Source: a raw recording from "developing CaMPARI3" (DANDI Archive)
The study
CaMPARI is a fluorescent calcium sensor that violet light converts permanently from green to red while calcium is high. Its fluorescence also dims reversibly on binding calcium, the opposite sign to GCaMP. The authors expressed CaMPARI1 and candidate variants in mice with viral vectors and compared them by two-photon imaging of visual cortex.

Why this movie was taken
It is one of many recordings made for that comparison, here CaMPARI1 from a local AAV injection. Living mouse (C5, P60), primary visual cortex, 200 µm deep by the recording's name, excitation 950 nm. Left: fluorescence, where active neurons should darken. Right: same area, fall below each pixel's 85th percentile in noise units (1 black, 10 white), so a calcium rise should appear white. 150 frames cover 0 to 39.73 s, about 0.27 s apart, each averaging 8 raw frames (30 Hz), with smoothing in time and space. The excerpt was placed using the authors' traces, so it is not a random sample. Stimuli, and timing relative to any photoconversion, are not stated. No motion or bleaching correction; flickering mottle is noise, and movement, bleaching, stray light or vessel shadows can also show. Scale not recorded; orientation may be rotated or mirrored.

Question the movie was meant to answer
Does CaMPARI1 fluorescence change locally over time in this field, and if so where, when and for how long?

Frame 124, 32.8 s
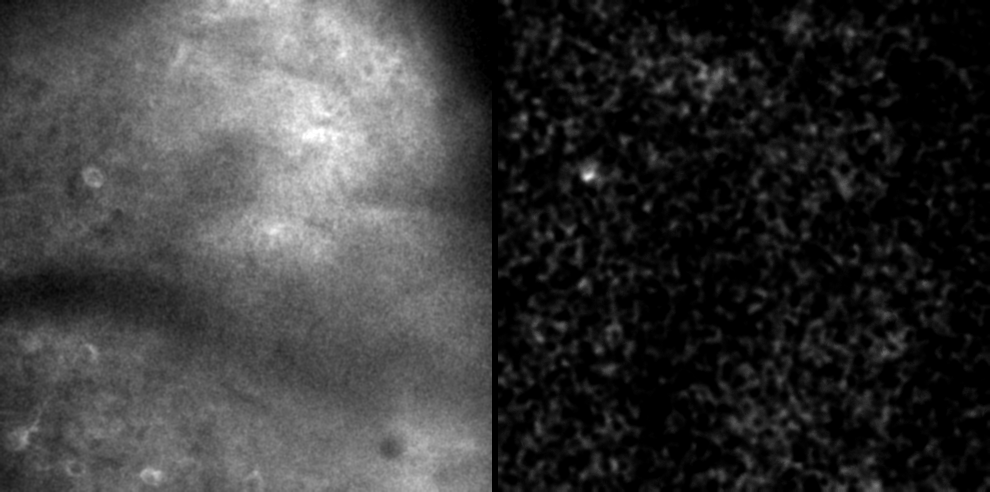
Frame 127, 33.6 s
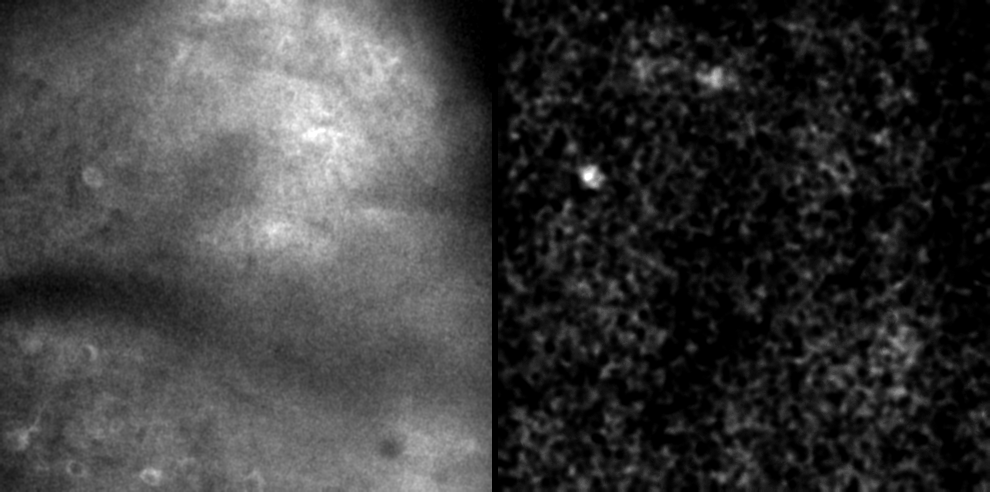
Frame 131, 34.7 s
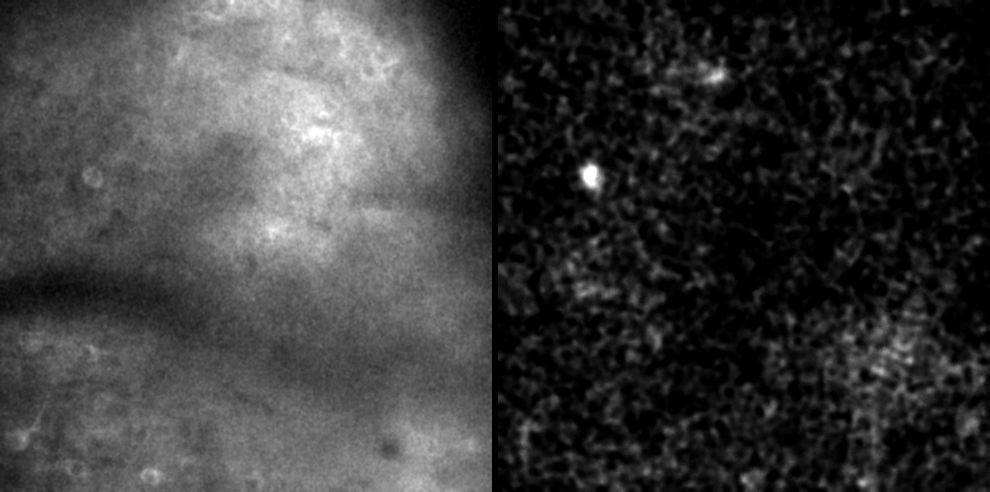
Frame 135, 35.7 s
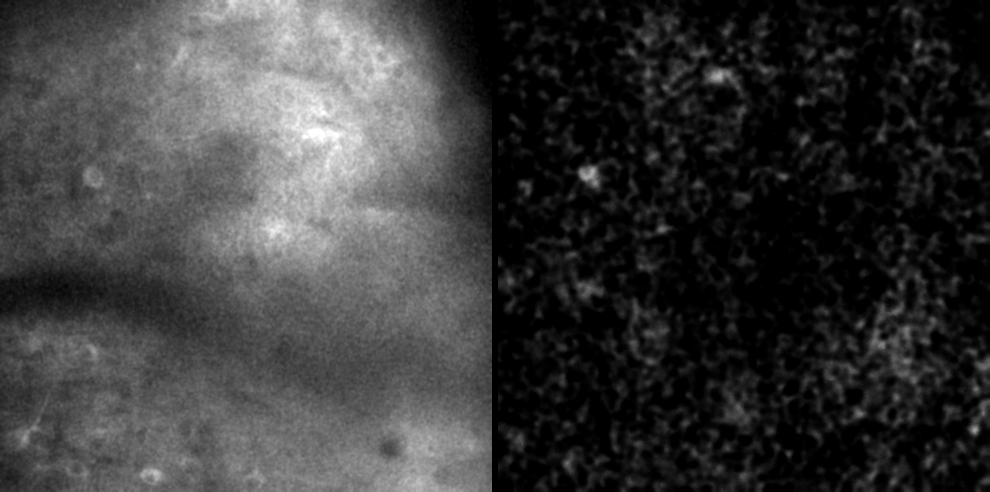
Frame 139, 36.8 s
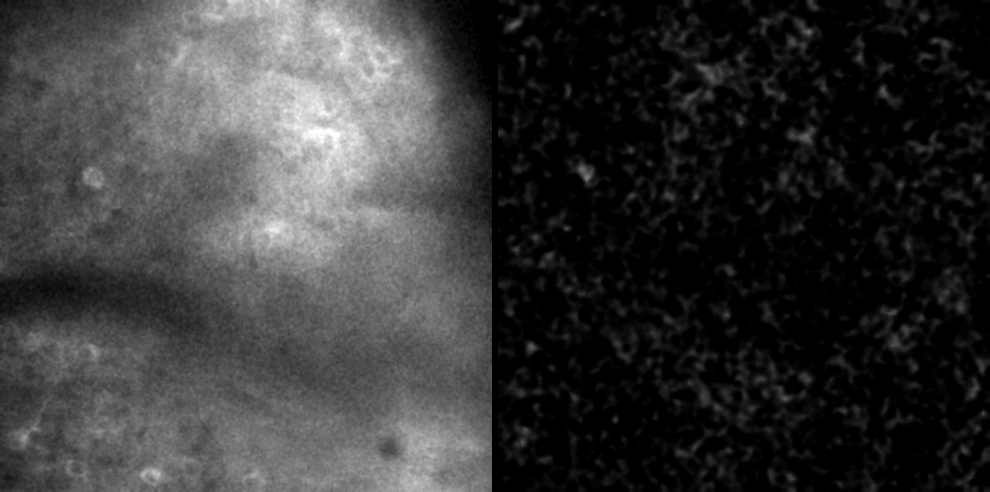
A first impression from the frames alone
One soma dims by about 19% and recovers, while the edge neuron shows no event of its own. Seen: the isolated neuron begins to dim at about 32.0 s, is deepest near 34.4 s, holds until about 34.9 s, and merges with its surroundings by 38.4 s. The deficit is soma-sized and several times that of the tissue around it. The edge neuron falls only about 5%, like its surroundings. The thin ring and dark nucleus stay visible while the deficit is deep. Known: CaMPARI1 dims reversibly on binding calcium. Inferred: this is the clearest somatic calcium event in the clip. A field-wide movement or light change does not readily explain it, because the other bright ring cell should then have dimmed too.

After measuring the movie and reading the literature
One neuron dims alone; field shares 12-second rhythm
One mouse visual-cortex neuron dims by about a fifth for roughly 3.5 seconds while ten other bright cell bodies checked do not, as expected for a calcium response with this sensor, and a faint 12-second rhythm shared by all six recordings suggests a repeating stimulus that the files do not record.

Two tests are missing and one came out unhelpful. There is no z-stack and no stimulus log, and the cell's dark core dims as much as its ring (17% against 19%), so the deficit is not tied to cytoplasm. Light from cytoplasm above and below the nucleus could cause this; that is untested.

What is seen is nevertheless clear. A neuron lying alone above the vessel shadow darkens from about 31.8 s, is darkest at 34.4 s, and has a half-width of 3.5 s. Of 11 cell bodies measured, only this one falls locally: 13.8% beyond its surround, against at most 1.6% in the other ten and 5.9% at any of 383 random positions. The bright edge neuron shows nothing of its own. Lateral shift is at most 0.2 pixel, and the dimmed cell is the same picture at lower contrast, neither smaller nor blurrier. Fine structure nearby loses 9% of its contrast, so a small axial contribution remains possible.

A calcium rise, read through a sensor that dims with calcium, is about 90% likely. Similar single-cell dips beat the brightening null in 4 of 5 other movies, but in none of the second field from this mouse. The clip was chosen for its clearest dip, so it says nothing about how common such events are.

A wider window shows the edge neuron dipping near 11 s and at 20-24 s, the second time together with the isolated cell. These events are about 12 s apart. Folding six recordings by absolute raw frame explains the spacing: field brightness steps down by about 2-4% at one phase of a 360-frame, 12.0 s cycle, in 18 of 19 testable cycles. Recordings from other mice predict a left-out one with mean r=0.66 (p=0.001), and 0.59 (p=0.002) with the strongest-dip cycle removed; aligning by clip time gives only 0.44. Against this, cell traces predict across mice in only 4 of 6 movies, and the recording length is not a whole number of cycles.

Earlier CaMPARI work used 4 s gratings and 8 s gray, so an unrecorded stimulus is the likely clock, though its cause is untested. Neuropil calcium and haemodynamic shading, which lowers even GFP during gratings, both fit the field dimming. Monitor light is disfavoured, weakly in this movie.

The nearest paper opened, PMC9871923, already reports CaMPARI1 neurons dimming during gratings in mouse V1. The biology is ordinary; what is left is the probable 12 s clock in these files.

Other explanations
1. Axial movement of A: about 5%. For: no z-stack; fine-structure contrast near A falls 9% (3-7% in the other three regions) and correlates 0.68 with A. Against: E and nine other somata do not dim locally; shape kept; shift at most 0.2 px.
2. Haemodynamic shading or laser change for the soma dip: under 3%, since the annulus falls 3.3%. For the 2-4% field rhythm it remains a serious rival to neuropil calcium: GFP alone falls in V1 during gratings (PMC12119086).
3. Stray monitor light as the field rhythm: less likely. The drop is a near-constant fraction of brightness in most movies, but the relation is weak in the main movie (r 0.37) and V15 (r 0.30).
4. Averaging, projection or excerpting: the movie is a single plane, with 8-frame averaging and 0.4 s smoothing, which can blur onset but not make a 3.5 s local deficit. Choosing the clip for its clearest dip inflates how striking A looks, and cannot give a typical rate. For the rhythm, clip alignment explains less (0.44 against 0.66) and removing the strongest-dip cycle leaves it.
5. Spontaneous calcium in A: about 20-25%.
6. Bleaching: under 1%, because it recovers.
7. Vasomotion as the rhythm: unlikely, as it should not share phase with recording start across four mice (inference).

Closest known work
Nearest, PMC9871923 (opened): CaMPARI1 against CaMPARI2 in mouse V1, 950 nm, 30 Hz, 512x512; some neurons dim during gratings (4 s, then 4 or 8 s gray), and the Fig. 4A caption describes example traces. Same sensor, area and kind of event; differs in having known stimuli and trial statistics. What is left as new is only that these particular files appear to carry a 12 s cycle.
PMC6202339 (opened): CaMPARI2 fluorescence changes to eight grating directions in mouse V1; different sensor.
PMC10570384 (opened): CaMPARI2 photoconversion with 4 s grating plus 8 s gray; same cycle length, different readout.
PMC12119086 (opened): GFP falls during gratings in mouse V1 through haemodynamic occlusion; bears on the field dimming, not on the soma dip.
PMC5519560 (seen in search, not opened): visually driven neuropil signals in V1.
Fosque et al. 2015, the original CaMPARI paper, was not available.

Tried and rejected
- Lateral drift: at most 0.2 px.
- Blur or magnification of A: no better fit.
- Noise: sign-flip null, 383 random positions and nine other somata.
- 8 s cycle, suggested by 9640 being close to 40x240: leave-out r -0.12.
- Clip-time artefact: r 0.44 against 0.66; strongest-dip cycle removed, still 0.59. The dip used there is the deepest my detector found, which is not always the authors' dip and in the main movie was A's.
- Period 180 frames also aligns phases; it is the second harmonic of 360 and was outside the leave-out scan, so it was not separately excluded.
- Additive monitor light: disfavoured, not excluded in the main movie or V15.
- Ring-only deficit: failed, the core dims as much.

